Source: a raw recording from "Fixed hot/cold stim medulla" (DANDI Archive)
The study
The authors image live larval zebrafish while the water flowing past is warmed and cooled, and ask how medulla neurons represent hot and cold stimuli.

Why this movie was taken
It is one of many planes recorded one after another, each during its own run of the same sequence; it was not chosen for what it shows and may be uneventful. Fish 90, 5 days post fertilisation, nac -/-; Elavl3-H2B:GCaMP6s; plane index 17, aimed at the medulla; neighbouring regions may be included. The indicator is in neuronal nuclei, which brighten when their neurons are active. One grey panel, 171 frames, 6.3 s each (15 raw frames averaged), 0-1068 s; 0.893 µm per pixel, field about 400 µm. Approximate temperature: near 24.8 °C to 29 s; 18.9 by 78 s; 25.0 by 103 s; 30.5 by 161 s; 33.4 by 216 s; near 32.3 until 320 s; 18.7 by 417 s, held to 497 s; near 25 at 541-626 s; near 32 at 663-733 s; 25.8 by 808 s; 18.6 by 925 s; 28.3 by 1007 s; 25.3 by 1051 s; 29.9 at the end. Smoothed 1.3 px; fixed contrast, gamma 0.75; no motion or bleaching correction. Speckle is photon noise; focus can drift. Averaging hides fast events; orientation may be rotated or mirrored.

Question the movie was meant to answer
Does nuclear fluorescence in this plane change with water temperature, and if so where and when?

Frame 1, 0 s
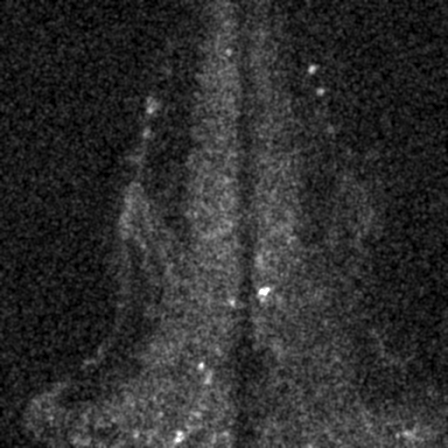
The medulla of a 5-day-old zebrafish relays sensory input to the motor circuits that drive swimming. From other work, thermosensory neurons, including those of the trigeminal ganglion, detect skin warming and cooling and send axons into the hindbrain. Neurons there can then signal hot, cold or the direction of change, helping the fish choose when to swim and turn. Here H2B-GCaMP6s reports calcium in neuronal nuclei; its slow rise and decay, plus 6.3 s averaging, favours sustained activity over single spikes. Cooling and warming will be repeated, so a true thermal response should recur with the stimulus, whereas a one-off change could be spontaneous activity or drift.

At about 24.8 °C, before the first cooling, most neurons show low nuclear calcium: two columns of dim, barely resolved nuclei flank a dark midline that is poor in labelled nuclei. The tissue broadens toward one end, probably the rostral hindbrain, and tapers toward the spinal cord. Thin lateral strands may be outlying neuron groups or ganglia. A few cells stand out, notably a very bright one or small cluster beside the midline, with fainter ones across it and in the broader region. They may be tonically active, strongly expressing or unhealthy; one frame cannot tell.

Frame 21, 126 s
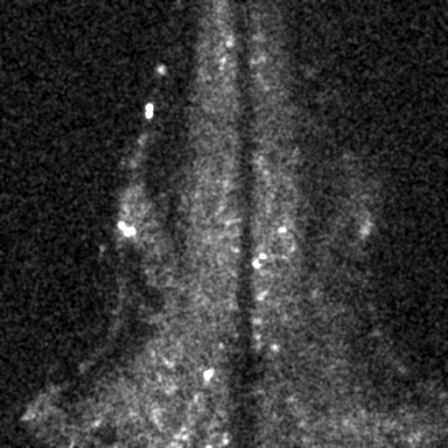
After the first rewarming, a small, scattered set of neurons raises its nuclear calcium, although the water is no longer warming: it reached 25 °C at 103 s and has eased back to about 24 °C. Two adjacent cells in one lateral cluster, probably a cranial ganglion, start to brighten at 113 s and peak at 126 s, and the opposite cluster brightens modestly. The pair had already been moderately bright at 19-82 s, so its activity fluctuates rather than switching on once. One cell in the broad hindbrain, a short row beside the midline and several nuclei toward the spinal cord also light up. A delayed response to the rise from 19 to 25 °C would explain this, but so might arousal, a movement bout or spontaneous activity. A focus shift is less likely at this moment, because the bright outlying pair on the same side stays steady from 107 to 126 s.

Cooling itself recruits little. An oblique row of nuclei in the broad region is about a tenth brighter at 63-82 s, near the coldest point, than earlier in the cooling, making it a weak candidate cold response; its larger rise came between 13 and 19 s, before cooling. The general brightening and the outlying pair also appeared by 19 s, so settling focus or spontaneous activity is likelier there. From 82 to 101 s that pair dims while cells on the opposite side reappear, and this reverses by 107 s. The fish probably tilted briefly through the plane, so the fading of the row then is ambiguous. Later warming should show which cells repeat.

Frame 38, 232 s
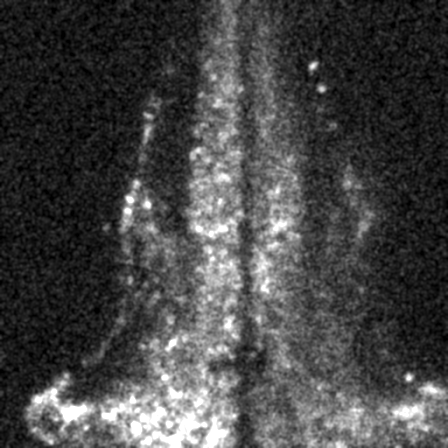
Hindbrain neurons become more active in two stages, and only the later one accompanies strong heat. At 132 s, within one 6.3 s step, many nuclei light up together near the spinal end, in the mid-medulla on both sides of the midline, and in the broad region on mainly one side. The water is still near 24 °C and the outlying cells hardly change, so a burst of neural activity, perhaps tied to arousal or a swim bout or delayed after the earlier rewarming, fits better than direct heat drive or a focus shift. The broad-region group then stays bright through the warming to 30 °C.

Between 207 and 226 s, as the water warms from about 31 to 33.7 °C, signal rises further in the broad region, by about 15-20% on both sides; sustained warmth-driven input or heat-evoked arousal would fit. At 232 s the broad region brightens by another quarter in one step, and the medullary columns brighten with it, although the temperature has passed its peak. That is too abrupt for the slow heating alone and suggests a burst of activity, perhaps with struggling, or another shift.

The imaged tissue also changed. Between 157 and 163 s, one outlying bright pair fades while another appears on the opposite side and the spinal-end nuclei weaken; a dark patch later opens at the midline. The fish probably tilted again, as it did briefly at 82-101 s.

The ganglion pair falls by 138 s, partly recovers at 151 s and is dim by 176 s, so it does not track rising temperature. The broad-region row is brighter during warming than it was in the cold, so it is not cold-specific.

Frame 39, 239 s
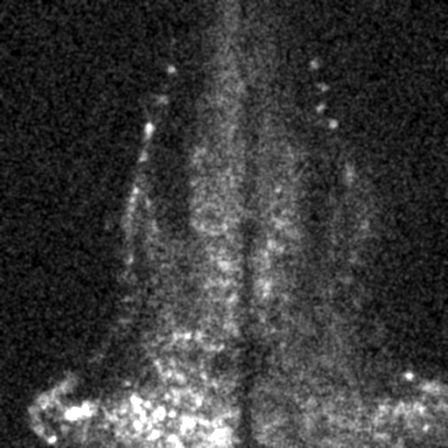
The fish has most likely moved, bringing a different layer of neurons into the imaged plane, rather than the medulla falling silent. Water stays near 32–33 °C, yet within one 6.3 s step the medullary columns lose most of their bright nuclei, including a short row in the column on the brighter side, and become diffuse. At the same time, the three brightest cells in that side's lateral chain disappear, while other nuclei appear farther along it toward the spinal cord and in the outlying row opposite. These strands are probably cranial sensory ganglia, perhaps vagal.

Ending activity could contribute, but H2B-GCaMP6s usually decays slowly, and simultaneous loss and appearance of cells on both sides fits displacement better. The broad hindbrain on one side stays bright, though its nuclear pattern changes, so a general loss of signal is unlikely. The widespread rise I noted at 232 s may therefore have been partly movement too, and is weak evidence for a heat response.

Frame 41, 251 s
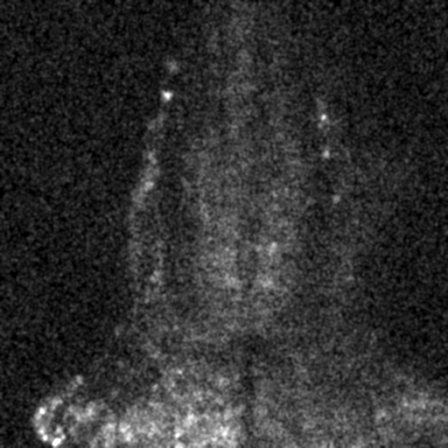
The fish is still shifting through the imaged plane, so this dimming is poor evidence that its neurons are falling silent. Water stays near 32–33 °C, yet over 12 s the bright nuclei of the broad hindbrain fade and blur in two steps, the row nearest the medulla disappears, and the medullary columns lose definition along with much of the dark midline between them.

The lateral chains best support displacement. On one side, two cells toward the spinal cord brighten at 245 s, but only one remains bright at 251 s; opposite, the visible cells are replaced by others progressively farther from the spinal cord. The hooked group of nuclei at the rostral margin becomes a ring, as expected from sectioning it at another depth. Heat-evoked struggling could have loosened the fish, as could warming of the mount; neither is visible.

My 239 s point that the broad hindbrain stayed bright no longer holds. Adaptation to steady heat may contribute, but cannot be separated here.

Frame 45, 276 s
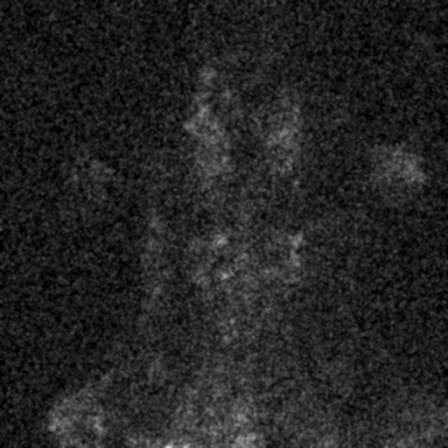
The fish keeps moving through the imaged plane, so the medulla is now being sampled at a clearly different depth, while the water stays near 32–33 °C. The lateral chain on the brighter side loses its cells from the spinal end first and is only a faint strand by 276 s; the opposite chain is nearly gone by 270 s. This is what a sloping row of cells leaving the plane would look like.

Meanwhile, a diffuse patch emerges far to one side of the medulla from 264 s, and a weaker counterpart appears opposite by 276 s. Two clusters flanking a dark midline also resolve near the spinal cord. Matched structures arriving one side first suggest a tilted descent or ascent, more than neurons switching on. The overall dimming suggests deeper, more scattering tissue, though adaptation to heat could contribute.

The patches may be cranial ganglia, perhaps vagal, making my similar label for the chains less secure. Cells seen before about 230 s can no longer be followed here.

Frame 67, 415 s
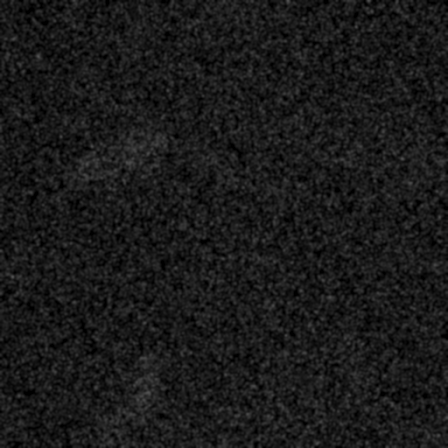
The fish has now moved so far that its medulla has left the imaged plane, so cooling has not been shown to silence these neurons. From 276 to 346 s the drift slows: paired clusters still flank the midline, with a small ring of nuclei rostral to them. Between 346 and 371 s, as the water cools from roughly 29 to 25 °C, these groups vanish together, leaving mainly the lateral patches. Even quiet nuclei normally keep some GCaMP6s fluorescence, so near-total darkness argues for lost tissue rather than inactivity.

The patch that appeared first is also the first to fade; its partner becomes an oblique streak by 390 s and is barely visible by 415 s. That order supports a tilted passage, probably through ventral ganglia below the brain. Cooling did not return the fish to its earlier position, so reversible thermal expansion of the mount is a poor sole explanation. A cold response in medullary neurons cannot be tested here.

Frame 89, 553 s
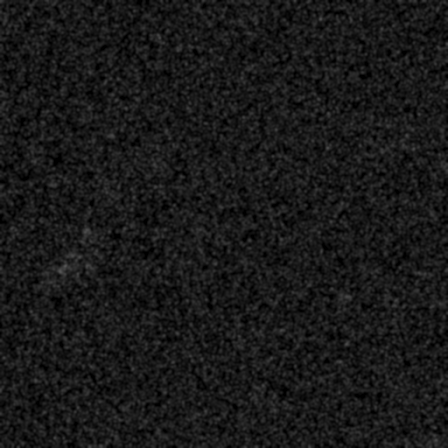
The medulla is still outside the imaged plane, so neither the cold hold near 18.5 °C nor the rewarming to about 25 °C can be tested in its neurons. The oblique streak left at 415 s breaks into two faint pieces by 440 s and then sinks nearly into the noise, along with the weak patch on the same side. By 459 s a small oblique patch stands out between their former positions. It stays in nearly the same place through 553 s, looking thinner in some frames and broader in others, so the drift has probably slowed.

This patch may be the edge of a ventral ganglion or weakly autofluorescent tissue; no nuclei resolve. It appears during steady cold and persists through rewarming, so it does not track temperature. With the water back near its starting temperature and the medulla still absent, simple reversible expansion of the mount is even less likely. The fish has probably slipped lastingly. If it was mounted dorsal side up beneath the objective, reaching tissue below the brain means it rose toward the lens, or the focus moved down, rather than that it sank.

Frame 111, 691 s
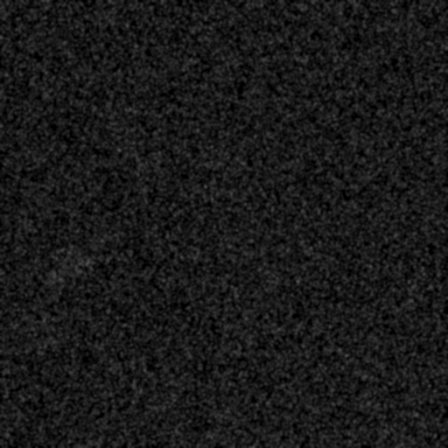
The medulla stays out of the imaged plane, so this second warming, from about 25 °C to near 32 °C, passes without a test of its neurons. Only the faint oblique patch persists, in nearly the same place from 553 to 691 s, and no nuclei resolve in it. It does not brighten lastingly as the water warms after 626 s; if anything it is slightly weaker at 653-691 s. That fits an edge of ventral tissue or weak autofluorescence better than heat-activated neurons, though a weak response would be lost in photon noise at this signal level.

Most of the movement now seems to be over. Returning to roughly the temperature at which the large displacement occurred neither restores the medulla nor sets off another obvious shift, so the earlier movement was probably a lasting slip of the fish, or a lasting loss of focus, rather than a repeatable effect of heat on the mount.

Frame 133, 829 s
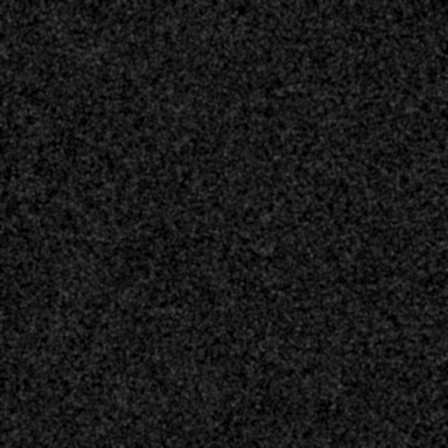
The medulla remains outside the imaged plane, so cooling from about 32 °C to roughly 25 °C again goes untested in its neurons. The faint oblique patch, the last clearly visible tissue, fades gradually: it is clear around 700-716 s, weaker but present through about 792 s, and no longer separable from photon noise at 817-829 s. From about 716 s, a second faint piece emerges just rostral to it, and this outlasts the patch itself, leaving a trace at 817-829 s.

Cooling is unlikely to have switched this tissue off, since the patch first appeared during the steady cold hold. A small further displacement is likelier: one piece thins while its neighbour appears, as when a sloping edge of tissue slides through the plane. Bleaching of so weak a signal could contribute to the fading, but not to the arrival of a new piece. My 691 s view that most of the movement was over now looks less secure; slow residual drift probably continues.

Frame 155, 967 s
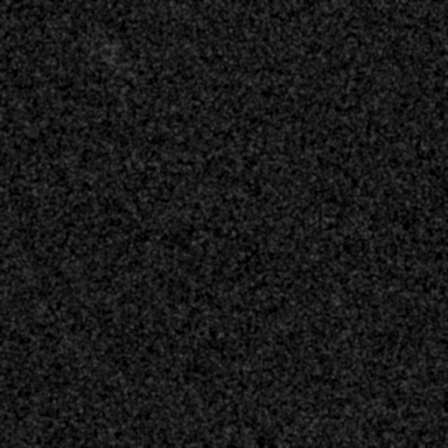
The medulla remains outside the imaged plane, so this second cooling, from about 25 °C to 18.5 °C by 925 s, and the cold hold near 18.4 °C again pass without a test of its neurons; at 967 s the water has not yet begun to rewarm.

From about 886 s, during the cooling, a very faint, diffuse patch becomes detectable near the end of the field that earlier held the spinal cord. It strengthens through 917-942 s and is clearer still at 949-967 s. Its recurrence in the same place makes chance noise unlikely, but it contains no resolvable nuclei. Weakly labelled or autofluorescent tissue slowly entering the plane would explain it, in keeping with the residual drift I suspected at 829 s. Because it emerges as the water cools and grows during the cold, a temperature-linked movement of the mount or a cold-driven signal cannot be excluded. It was not seen there during the first cold hold, though the plane then lay elsewhere, and one weak, unidentified patch is no evidence for a neuronal response.

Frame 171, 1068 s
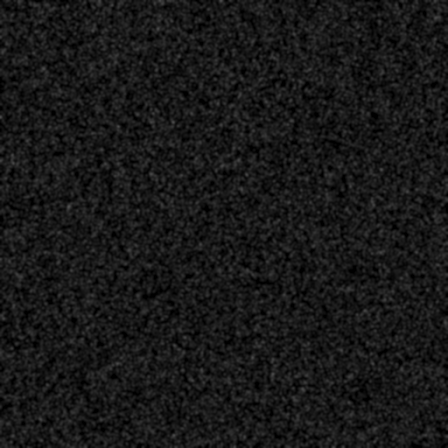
The medulla never returns to the imaged plane, so the last rewarming to about 28 °C, the dip to 25 °C and the final rise to near 30 °C also go untested in its neurons. The diffuse patch I noted at 967 s is strongest at 974-980 s, while the water is still only 18.5-19.5 °C. It weakens from 986 s as rapid warming starts, remains barely discernible at about 28 °C up to 1024 s, and is lost in photon noise by 1043 s. Having grown in the cold and faded with warming, it could reflect a small temperature-linked movement of the mount, but one such passage cannot be told from slow drift. With no nuclei resolved, weakly labelled or autofluorescent tissue grazing the plane remains likelier than a cold-responding neuron.

The recording therefore cannot say by itself whether this plane encodes temperature. Medullary neurons were sampled reasonably only until about 230 s, with a brief tilt at 82-101 s and a more lasting one from 163 s. The candidate cold-related row and the warm-related brightening were never re-tested in the same cells, and the later darkness reflects lost tissue rather than silent neurons.

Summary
From other work, skin thermosensory neurons send temperature signals into the hindbrain, where neurons can represent hot, cold or the direction of change and influence swimming. Here nuclear GCaMP6s reports sustained activity in such neurons. At 0 s, near 24.8 °C, most medullary nuclei are dim, with a few bright cells. An oblique row in the broad, rostral hindbrain is slightly brighter at 63-82 s, near the coldest point, but most of its rise came by 19 s, before cooling. Scattered neurons brighten by 126 s, and at 132 s many nuclei along the medulla and in the broad region light up within one step, while the water is still near 24 °C. The broad hindbrain brightens further, mainly on one side, as the water approaches 33.7 °C at 226 s. The fish tilts briefly at 82-101 s and again at 163 s, and a large displacement follows from 239 s. Recognisable brain tissue is lost between 346 and 371 s, and only faint patches remain, intermittently, almost to the end. The later darkness reflects lost tissue, not silenced neurons.

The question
This movie does not answer it reliably on its own. Nuclear fluorescence changes while temperature changes, most of all in the broad hindbrain, which brightens at 207-226 s as the water reaches its hottest. But the rise at 132 s precedes the warming, the jump at 232 s comes after the peak and just before the displacement, and tilts at 82-101 and 163 s changed the cells in view. The oblique row is brighter in heat than in cold, so it is not a cold response. The second cooling and later warmings, which would have tested repeatability, passed with the medulla out of plane (415, 691 and 1068 s); absence of signal there is not absence of response. A neighbouring plane of the same fish, given the same sequence and kept in view, offers a comparison: its broad hindbrain brightens in both hot periods (by roughly 85% and 65% over its level at 25 °C) and returns to or near baseline in both cold periods. A real warmth-related component here is therefore likely, although that plane also tilts slightly in heat.

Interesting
1. Neurons in the broad hindbrain become more uneven between sides, from about 1.3-fold at 0 s to 1.6-fold at 239 s. The neighbouring plane shows the same bias in heat, which argues against a single momentary turn. It could be lateralised heat-related activity or a lasting tilt that samples different layers. Confidence in a neural cause is low. Volumetric imaging with tail or motor-nerve recording, after registration, would separate them.

2. The multi-site brightening at 132 s comes about 50 s after the first rewarming began, with the water near 24 °C. In the neighbouring plane the medullary columns also rise at 119-138 s, and again after both later rewarmings from cold (about 565-620 and 1018-1043 s), the last while the water is near 28 °C. This could be a delayed response to rewarming, or a change in arousal. Two ganglion cells that peak just before it fluctuate at both cold and neutral temperatures, so they are probably not temperature signals. Confidence that the burst is neural is moderate; its cause is uncertain. Repeated cold-to-neutral steps with tail recording and a calcium-insensitive nuclear label would test it.

3. The largest displacement begins near the heat peak and does not reverse with cooling or repeat clearly with later warming. It carries the plane away from the dorsal hindbrain, so the fish probably rose toward the objective, or the focus dropped, rather than the fish sinking. Heat-evoked struggling may have loosened the fish, or the mount may have slipped. Displacement is very likely; its cause is uncertain. Tail video, paralysed fish and fluorescent beads in the mount would distinguish these causes.

